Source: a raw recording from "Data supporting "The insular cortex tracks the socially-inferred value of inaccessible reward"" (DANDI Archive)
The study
Male mice learned that a cue predicts a chocolate milkshake, then on separate days got the cue with the reward out of reach while three, one or no other mice could get it. Each session was followed by innocuous and painful stimuli. The collection was made to ask how the anterior insular cortex represents a reward only others can reach, and whether exclusion changes responses to pain.

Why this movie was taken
It is part of a tone-only control session, in which no mouse can reach the milkshake. Awake C57BL/6J male Cage20-M1, intermediate rank; head-mounted one-photon miniscope through a GRIN lens. GCaMP7f brightens when neurons are active. Left: fluorescence, fixed contrast. Right: dF/F in the same field against each pixel's 25th percentile in this clip, black -8.5% to white +58.8%. The excerpt starts 23.7 min into a 56 min recording: 200 frames over 59.7 s, about 0.3 s apart, each averaging 3 raw frames. Cue times and scale are unknown. The stored movie was motion-corrected, 8-bit and apparently spatially filtered; dF/F is relative and dark halos may be artefacts. The clip was not chosen for its content and may be uneventful.

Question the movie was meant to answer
Where and when, if at all, does calcium activity change across the field during this minute of a control session?

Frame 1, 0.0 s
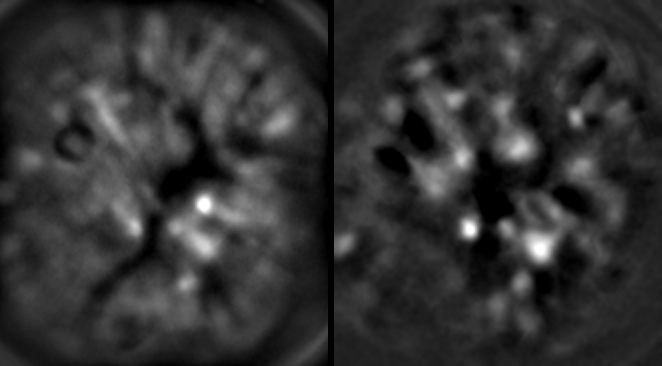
The anterior insular cortex contains excitatory and inhibitory neurons that combine taste, visceral, pain and social signals. When a neuron fires, calcium enters through voltage-gated channels and GCaMP7f brightens; the signal rises quickly but fades over hundreds of milliseconds or longer, so bursts of spikes blur into one transient. A branching blood vessel, dark because haemoglobin absorbs light and the lumen holds no indicator, runs between the labelled cells. One-photon light also collects out-of-focus neuropil, so not every soft patch is a single neuron. The wider study asks how this network represents a reward that only others can reach; this tone-only session provides the comparison in which nobody can reach it.

The network is already unevenly active. A compact source beside the vessel and a broader one across it stand well above their own low levels in dF/F, with weaker elevations scattered through the central tissue, probably recent firing in a subset of neurons. The brightest compact source in raw fluorescence is not a matching dF/F peak; it is at the display limit, so its brightness more likely reflects high indicator content, resting calcium or sustained activity than a fresh transient. Deep negative patches cannot be read as inhibition: the baseline is each site's own 25th percentile over the whole clip, so a negative patch only says that a site is dimmer now than for most of the minute, and filter halos can add to this. One frame cannot show whether signals are rising or decaying, or any link to a tone.

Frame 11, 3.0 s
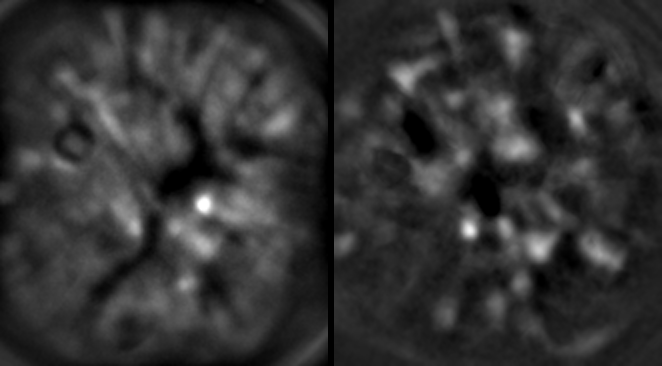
Activity is being redistributed across the insular network rather than rising everywhere. The sources active at the start fade gradually: the broad one across the vessel loses about a third of its dF/F over 3 s and the compact vessel-side source roughly a sixth, while one of the central pair brightens until about 1.2 s before it too declines. Isolated GCaMP7f transients are far briefer (about 0.13 s decay after ten spikes in granule-cell boutons, PMC12045362). Continued firing at a falling rate would stretch the decay, but slow calcium clearance in cell bodies or blurred neighbours would too, so the decay alone does not show spiking.

Meanwhile, other sources switch on. From about 1.5 s, an elongated one peripheral to the broad source climbs, and another strengthens beyond the ring-shaped structure, where raw fluorescence also rises. A cell at the ring's lower rim gives a small, brief rise at about 1.5-2.1 s that lifts it only just above zero, and a weaker source near the lens edge climbs as well. Ramps over a second or so suggest accumulating spikes, with neuropil perhaps contributing. The staggered starts argue against one synchronous volley.

Several negative patches shrink towards baseline, as sites that were below their usual level recover. Nothing ties these onsets to a tone.

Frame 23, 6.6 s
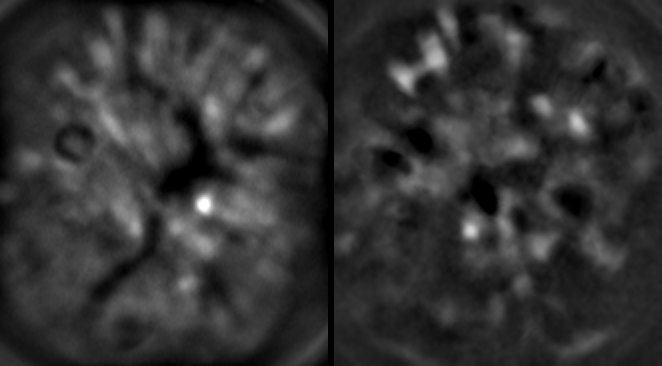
Activity keeps passing from one subset of insular sources to another. Next to the source that was already rising beyond the ring-shaped structure, a neighbour switches on from about 3.6 s, is strong by 4.8 s and stays high at 6.6 s, with raw fluorescence brightening at the same site. The first source peaks around 4.2-4.8 s and then eases slightly. Separate peaks suggest two cells recruited one after the other, though shared input or neuropil could explain their proximity as well as a direct connection could.

Across the vessel, a compact source strengthens to a peak near 5.4-6.0 s, and a new one appears beside it from about 5.4 s. Meanwhile the central pair, the broad source and its elongated neighbour all fade, so the elongated source's activity was brief; the vessel-side source dims more slowly.

One negative patch shrinks while another, near the brightest raw source, deepens. This could be reduced firing there or filtering, so inhibition is not established.

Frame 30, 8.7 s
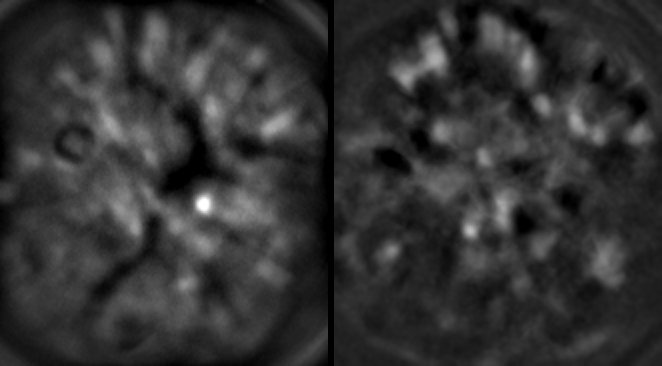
The active ensemble turns over again, this time across a wider part of the insular field. The pair beyond the ring-shaped structure fades slowly, and the compact source across the vessel dims from 6.9 s. Meanwhile, a chain of sources near the lens edge on the far side of that pair climbs from about 7.2 s; its innermost member also brightens in raw fluorescence. A broad source in the opposite periphery ramps up similarly, while two smaller ones strengthen beside the fading compact source and toward the lens edge.

From 8.1 to 8.7 s, weaker sources emerge centrally and in the previously quiet tissue across the vessel. One lies at the vessel junction, where the deep negative patch disappears as raw fluorescence brightens. Another stepped up nearby at about 7 s. The vessel and surrounding tissue keep their positions, so calcium entering cells beside or over the junction is a better explanation than brain movement, and the patch was probably a quiet site. This clustering suggests wider recruitment, perhaps through shared input, but the onsets remain staggered and no cue can be inferred.

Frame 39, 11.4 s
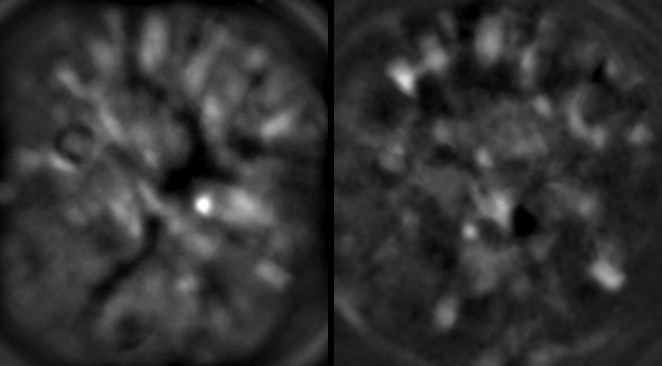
Activity narrows to fewer sources, so the wider recruitment noted at 8.7 s does not develop into a field-wide event. In the pair beyond the ring-shaped structure, the member nearer the ring climbs again from about 10.5 s and is among the strongest sources by 11.4 s, while its partner fades. This looks like a new burst in one cell and shows that the two can vary separately. The broad source in the opposite periphery also strengthens and sharpens, and a source beyond the vessel's lower branch switches on from about 10.5 s. Central sources at the vessel junction peak near 10.2-10.5 s and then ease, while part of the lens-edge chain decays.

At the ring's lower rim, the deep negative patch fills in from about 10.2 s and climbs to 16% by 11.4 s, where raw fluorescence is clearly brighter. This is the same cell that rose briefly at about 2 s, so it has fired again after a quiet period; the dark patch was simply its quiet state. The patch near the brightest raw source stays dark beside the active central source, so a filter halo remains possible there.

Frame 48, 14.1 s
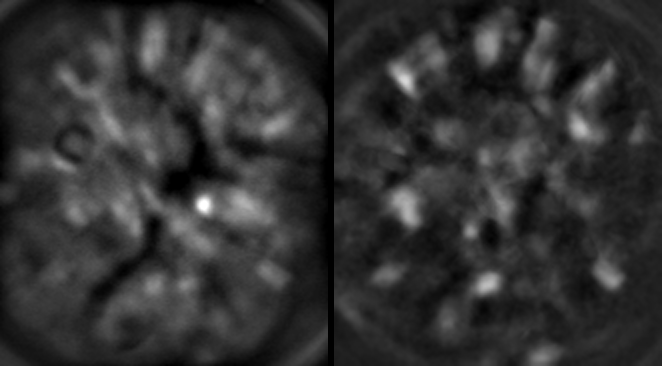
The insular network recruits a new, more widely spread subset, reversing the narrowing seen at 11.4 s. On the vessel's far side, opposite the pair beyond the ring, a curved group builds from about 12.0 s; its inner end peaks near 12.6-13.2 s, and an outer arm grows beside it as the dark patch there fills in. Below the ring, a source climbs steadily from about 11.7 s, reaching roughly a third above its low level by 13.8 s. Beyond the vessel's lower branch, another ramps over the same period, and a weaker one appears farther out below the ring by 13.8 s. Raw fluorescence brightens at both strong new sites, favouring real calcium transients. The overlapping but unequal ramps could reflect shared input reaching cells with different firing rates.

The reactivated cell and the central source meanwhile fade. The negative patch near the brightest raw source fills in from about 12 s as raw fluorescence there brightens steadily, so that site is being recruited or released from a halo as the central source fades. A separate, shallower patch over the lower vessel branch is now the darkest centrally. The vessel outlines stay in place.

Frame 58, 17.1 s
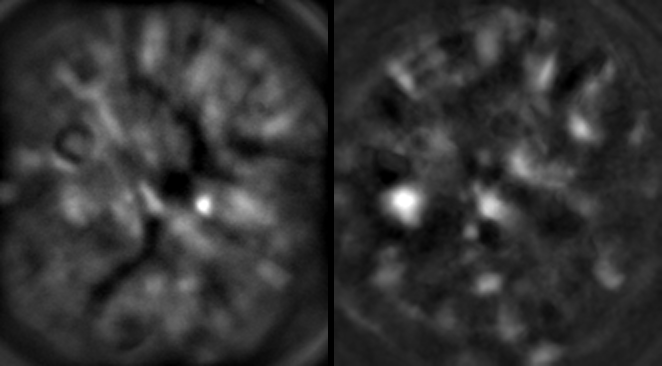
Activity concentrates in a few insular sources as most of the wider ensemble fades. The source below the ring keeps up the climb it began earlier and becomes the strongest in the field by about 16.2 s. Its dF/F then reaches the display limit, but raw fluorescence goes on rising to 17.1 s, so firing is still outrunning calcium clearance. The lower lobe of its two-lobed signal stops rising after about 14 s while the upper lobe continues, so one neuron probably fires a sustained burst beside a less active neighbour.

Two sources at the vessel's branching region also rise, peaking near 16.2-16.5 s, and a weaker band spreads from one of them by 17.1 s. Each steps up within about a second and sinks back more slowly, the asymmetry expected of calcium transients, and raw fluorescence brightens at both. The vessel's dark junction looks more compact because tissue at its edge has brightened; its outlines have not moved. Low baselines still exaggerate dF/F there.

Most peripheral sources decay at different rates, including the curved group's outer arm. The central negative patch that remains overlies the lower vessel branch, where blood absorption leaves little signal and filter halos weigh heavily.

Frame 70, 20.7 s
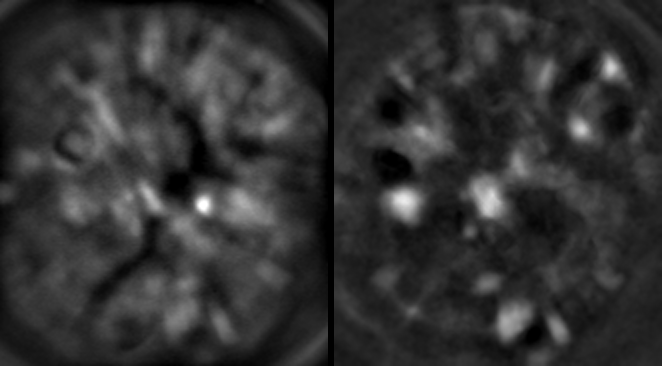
Activity moves into the periphery beyond the vessel's lower branch, where two neighbouring sources are recruited in sequence. A broad one emerges by 17.7 s and keeps strengthening to 20.7 s; a narrow one follows from about 18.3 s. Raw fluorescence brightens at both, so calcium entry in two cells, or cells plus processes, is likely. The dark gap between them may be a filter halo. On the opposite edge, another source climbs from about 18.9 s, making a purely local spread unlikely.

The source below the ring peaks at about 17.7 s in raw fluorescence, then fades over several seconds yet stays strong. Firing may be tapering, but slow calcium clearance after it stops would look alike.

At the vessel junction, the signal steps up again to its highest level at about 19.2 s before decaying. The small patch over the lower branch deepens until about 18.6 s, then brightens within about a second. The two sites therefore rise together rather than trading brightness, as a shifting vessel edge would make them do, and the vessel stays in place. Calcium entry in cells around the junction is the likelier reading. Negative patches flanking the ring deepen, which marks sites at their quietest or in a halo rather than inhibition.

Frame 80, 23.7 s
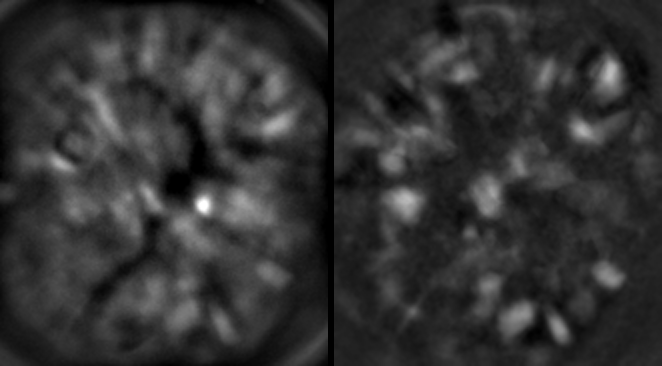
The insular network recruits another widely spread subset, with several onsets falling within about a second. At the ring's lower rim, the deep negative patch persists to about 22.5 s, then the cell climbs steeply to roughly 24% by 23.7 s, with raw fluorescence brightening at the same place. This is a third and larger transient in the cell that fired near 2 and 11.7 s, so the patch was its quiet state; its strong neighbour below the ring fades only modestly, so a weakening filter halo alone cannot explain it.

Over roughly the same period, the source near the lens edge beyond the brightest raw cell climbs again from about 22.5 s; it was last active around 12 s. Another source brightens across the upper vessel as an adjacent dark patch fills in. Raw fluorescence brightens at both. Sources near the opposite edge started earlier, by about 22.2 s. Shared input is possible, though the onsets are no more tightly aligned than in other seconds of the clip so far.

The vessel-junction signal decays smoothly, as a calcium transient would, while the pair beyond the lower branch fades slowly but stays active.

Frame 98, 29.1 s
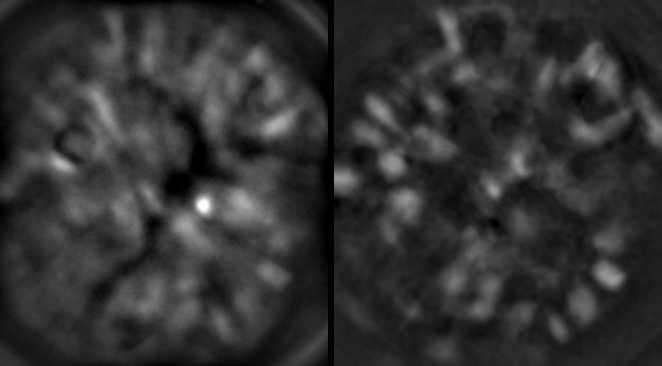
Insular activity turns over in two stages: gradual, local recruitment, then a staggered set of rises at scattered peripheral sites. The cell at the ring's lower rim peaks near 24.6 s, declines, gives a small second rise at about 27 s and declines again. Just beyond the ring, an elongated source strengthens to about 27.3 s, while another on the ring's inner side builds to 27.3-28.2 s. A smaller source separates from the strong cell below the ring by 26.4 s, probably the less active neighbour suspected earlier. Across the upper vessel, a peripheral source climbs from about 23.4 to 25.5 s and then holds, while the lens-edge source beyond the brightest raw cell peaks near 26 s. Beyond the lower vessel branch, the broad source fades as one closer to the lens edge climbs.

Between about 27.9 and 29.1 s, sources at widely separated parts of the lens edge and beside the lower branch brighten, with raw fluorescence rising at several. Shared input could recruit them together, but onsets this close are no denser than in many other seconds so far, and tissue sharpness and position stay constant. Independent bursts are therefore as likely. The vessel-junction signal decays to a compact spot.

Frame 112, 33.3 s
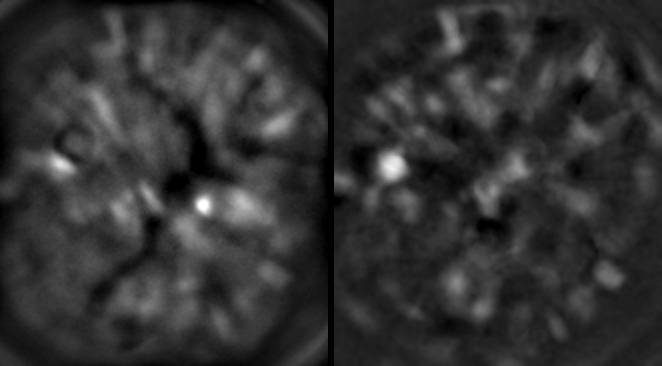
Activity concentrates in one insular cell while most of the ensemble from 29.1 s fades. The source at the ring's lower rim climbs from 29.1 to about 32.4 s, eases slightly by 33.3 s, and remains the strongest in the field. Raw fluorescence brightens there too. A ramp of about 3 s suggests repeated spiking that keeps calcium entry ahead of clearance, rather than one short burst. The dark patch on its outer side deepens as the cell brightens, fitting a filter halo better than inhibition.

Its neighbours and several lens-edge sources weaken, but the group beyond the lower branch is not silent: two of its members step up again at about 32.1-32.7 s. Beside the brightest raw cell, a broad source peaks around 30.6-31.8 s and eases, while weaker activity builds between ring and upper vessel from about 31.2 s.

At the vessel junction, a forked signal jumps up between 31.5 and 32.7 s, with a matching raw rise of about a third. The lower branch stays nearly constant meanwhile, darkening only slightly as part of a slow decline. A sharp local rise beside a vessel that does not move favours a new calcium transient in junction cells over vessel displacement or refocusing.

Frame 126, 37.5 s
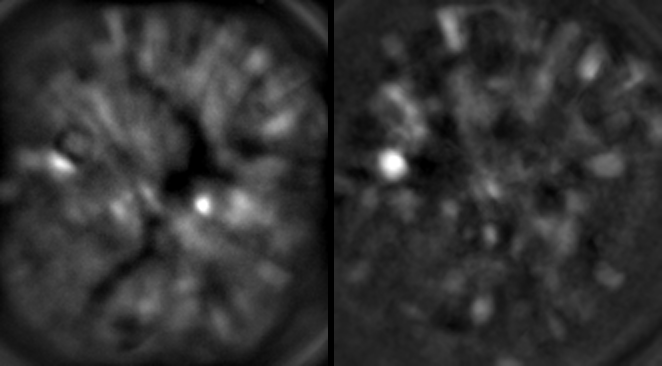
The cell at the ring's lower rim fires again on top of its existing signal while activity around it changes. Its dF/F sits at the display limit from about 34.8 s, but raw fluorescence shows a second step from 33.6 to about 36.6 s and then a fall by 37.5 s. The dip at 33.6 s and the renewed climb indicate at least two spike bursts rather than one steady plateau.

Just beyond the ring's upper side, scattered weak sources give way to a curved chain by 34.8 s, which peaks near 35.1-35.4 s and then eases. Several neighbours, or cells plus neuropil, may share input. The group beyond the lower vessel branch mostly fades, leaving one compact source.

At the vessel junction, the forked signal decays slowly after its rise. On the lower branch, a small source switches on between about 35.1 and 36.9 s, nearly doubling its raw fluorescence, with no matching rise at the junction. This fits a calcium transient in a cell beside the vessel; the vessel itself does not shift. Several sources toward the opposite lens edge also strengthen, most clearly from about 37 s, with raw support.

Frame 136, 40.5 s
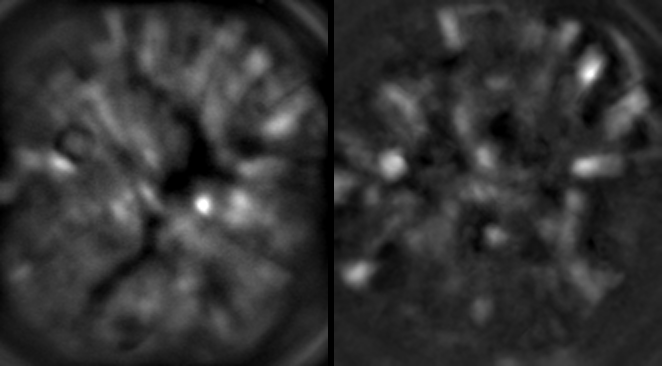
Activity shifts from the cell at the ring's lower rim to sources near the lens edge. That cell has been dimming since about 36.6 s and continues to fall, but it stays well above its low level, as expected if calcium clearance now overtakes entry. The curved chain beyond the ring fades to one elongated source.

Across the vessel, three peripheral sources strengthen, and raw fluorescence brightens at each. The compact one climbs steeply to about 39 s and then only slightly further; a second ramps up from about 38.1 s; the third elongates early, then concentrates toward its inner end, perhaps as one cell outpaces neighbouring cells or processes. On the opposite edge, below the ring, another source climbs from about 38.4 s, with a matching raw spot. Such distant, staggered ramps fit partly shared input or independent bursts better than local spread.

A vessel-side source appears only by about 40.2 s and is probably a new transient. A thin arc along the lens edge and deepening dark patches beside the active sources are more likely optical edge effects and filter halos than neuronal inhibition, because the tissue stays in register.

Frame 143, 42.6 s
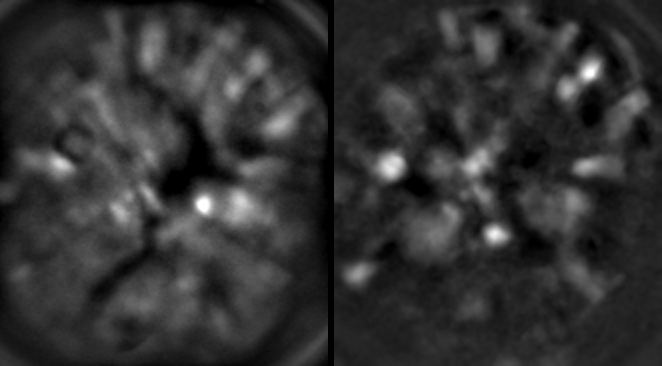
The insular network recruits a fresh scattered subset while some of the lens-edge activity from 40.5 s eases. Beside the strong compact source across the vessel, a neighbour ramps up from about 41 s and is bright by 42.6 s; a separate raw spot brightens there, so a second cell probably joins. Another source nearer the lens edge ramps up from about 41.4 s, also with raw support. The cell at the ring's lower rim stops dimming and rises modestly after about 41.4 s, suggesting renewed spiking; its inner dark patch deepens in step, fitting a filter halo.

The vessel-side source strengthens to about 41.4 s, then eases as an adjacent site toward the junction climbs, so the diagonal band is one source handing over to another. Two broad, diffuse patches, beside the lower branch and around the brightest raw cell, grow from about 41-42 s, probably from neuropil or out-of-focus cells. The compact source at the lower branch, first active near 36 s, climbs sharply again between 41.7 and 42.6 s. Its raw fluorescence rises while the vessel keeps its outline, so a second calcium transient in that cell is more likely than displacement or refocusing.

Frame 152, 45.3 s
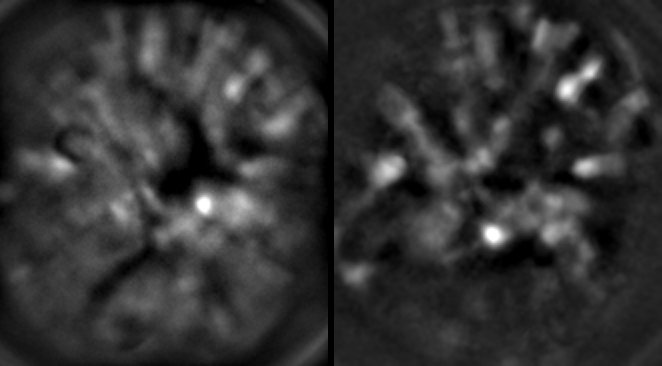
Insular activity spreads in the tissue between the brightest raw cell and the lower vessel branch. The diffuse patch beside that cell peaks near 43.5 s and fades on its outer side, while tissue nearer the branch keeps climbing and breaks into several smaller sources by 45.3 s. Raw fluorescence brightens beneath it, so neighbouring cells and neuropil are probably recruited in turn. The compact source at the branch strengthens in place from about 44.4 s, as expected of a calcium transient growing through repeated spiking. The other diffuse patch, across the branch, eases.

In the pair across the vessel, the later-recruited inner cell climbs while its partner fades from about 42.9 s, so the two are not simply sharing one signal. The cell at the ring's lower rim dims, ending its brief renewed rise, and its inner dark patch shrinks, as expected of a filter halo.

Long radial bands emerge on both sides of the upper vessel by 45.0 s, as tissue beside the ring brightens and opens its outline into an arc, and dark zones deepen over the vessel. The vessel edges neither shift nor blur, so the bands probably report several cells or their neuropil, with lens aberration stretching them, while the dark zones fit filter halos of the bright surroundings.

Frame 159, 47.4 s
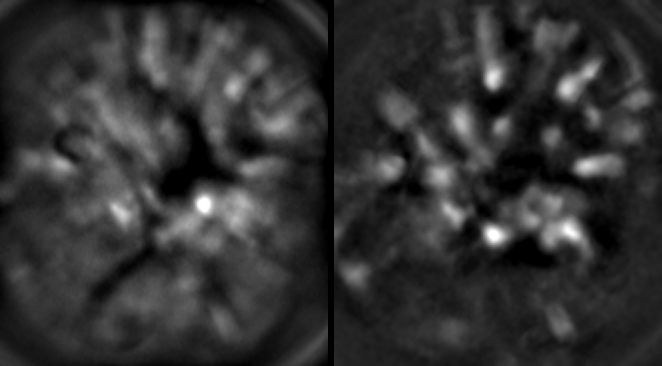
Insular activity resolves from broad bands and patches into separate cell-sized sources, several recruited within about 1 s. At the inner end of a radial band beside the upper vessel, a compact source climbs from about 45.3 s and is strong by 46.8 s. An elongated one between ring and vessel ramps more slowly, to 47.4 s. Below the brightest raw cell, the outermost part of the active group strengthens steadily, so that cluster is not one shared neuropil signal.

On the ring side of the lower branch, a small source emerges from the fading diffuse patch, and raw fluorescence brightens there. Far beyond the branch, the narrow source that was active around 20 s switches on again from about 46.2 s in otherwise quiet tissue, also with raw support, making a repeat calcium transient in the same cell likely.

The cell at the ring's lower rim and the pair across the vessel ease. Partly shared input could explain the scattered onsets, though they are only about as clustered as independently timed bursts would be. The bands fragment because different parts rise and fall at different times; tissue sharpness and vessel position stay constant, and the widening dark zones around the vessel fit halos of the brighter surroundings.

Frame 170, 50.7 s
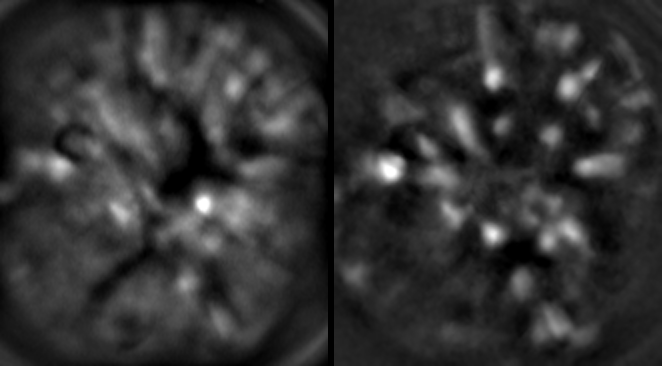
The insular network shifts from the cluster below the brightest raw cell toward one strongly active cell and newly recruited tissue farther out. The cell at the ring's lower rim climbs again from about 47.4 s and is the strongest source by 50.1-50.7 s, with raw fluorescence brightening beneath it. This rise takes over 3 s, slower than its steep rise at 22.5-24.6 s, so the cell fires in repeated spike trains of differing intensity, each starting before the last signal has cleared.

Two neighbours on its vessel side peak in turn, near 48.0 and 48.6-49.2 s, then fade, so the local group does not share one time course. The cluster's outermost arm also decays, leaving two more distinct sources.

Beyond that cluster, a compact source emerges by about 49.5-50.1 s over a clear new raw spot, probably a fresh transient. The source that appeared from 46.2 s broadens and gains a weaker neighbour over the same second, so shared input is possible. Dark zones around the vessel lighten late as the surrounding cluster fades, which fits weakening filter halos.

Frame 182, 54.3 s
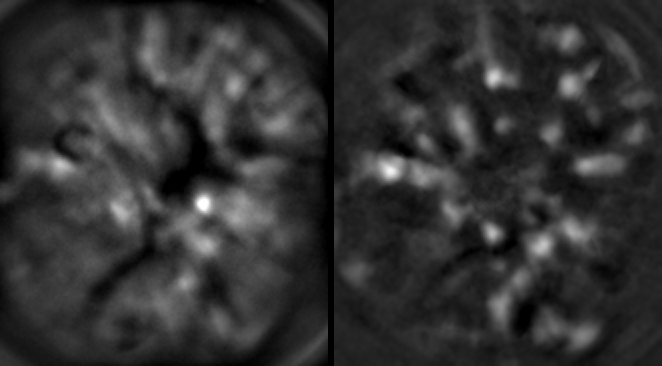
Insular activity shifts from the cell at the ring's lower rim to the tissue below the brightest raw cell. The rim cell dims slowly after about 51.3 s but stays elevated at 54.3 s; a weaker band on its vessel side strengthens to about 53 s, then eases.

In the cluster, the inner remaining source climbs from about 51 s and overtakes its fading partner by 54 s, with clear raw brightening. It lies where the broad source led the field at 0 s, so the same cell, or a close neighbour, is probably active again after most of a minute. The compact source beyond it eases, while an elongated neighbour switches on from about 52.8 s and reaches roughly 24% by 54.0 s. Farther out, the broad source weakens as its once weaker neighbour grows, so that pair also separates in time.

The elongated neighbour brightens strongly in raw fluorescence, which favours a new calcium transient; the dark strip beside it probably combines low signal with a filter halo. A thin negative line sharpens along the lower vessel branch from 53.7 s, but the branch neither moves nor blurs, so the line's origin is uncertain and it does not undermine the nearby sources.

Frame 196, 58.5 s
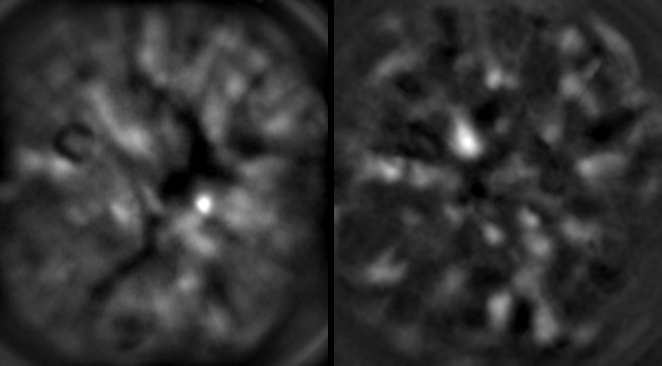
Insular activity concentrates in one cell between the ring and the upper vessel as the rim cell keeps dimming. Its elongated source, already active near 49 s, climbs from about 54.6 s, most quickly from 56.1 s on, and condenses at its vessel-side end, becoming the strongest in the field by about 57.6 s. Raw fluorescence rises by about half at the same place, so one neuron is probably firing faster than calcium can be cleared, outpacing its processes or neighbours.

Beyond the lower branch, the elongated source recruited earlier peaks near 55.5 s and a neighbour farther out peaks about a second later, both then fading. Far below the ring, a source emerges in quiet tissue from about 56.4 s, peaks near 57.6-57.9 s and eases, probably a separate local transient. In the cluster below the brightest raw cell, the leading source fades while a smaller one beside it brightens by 57.6 s.

A thin streak beside the lower branch turns faintly positive by 55.8 s, then fades; it could be a fine process or a vessel-edge effect. Dark zones beside the upper vessel deepen by 58.5 s beside the brightening cell, as a halo would.

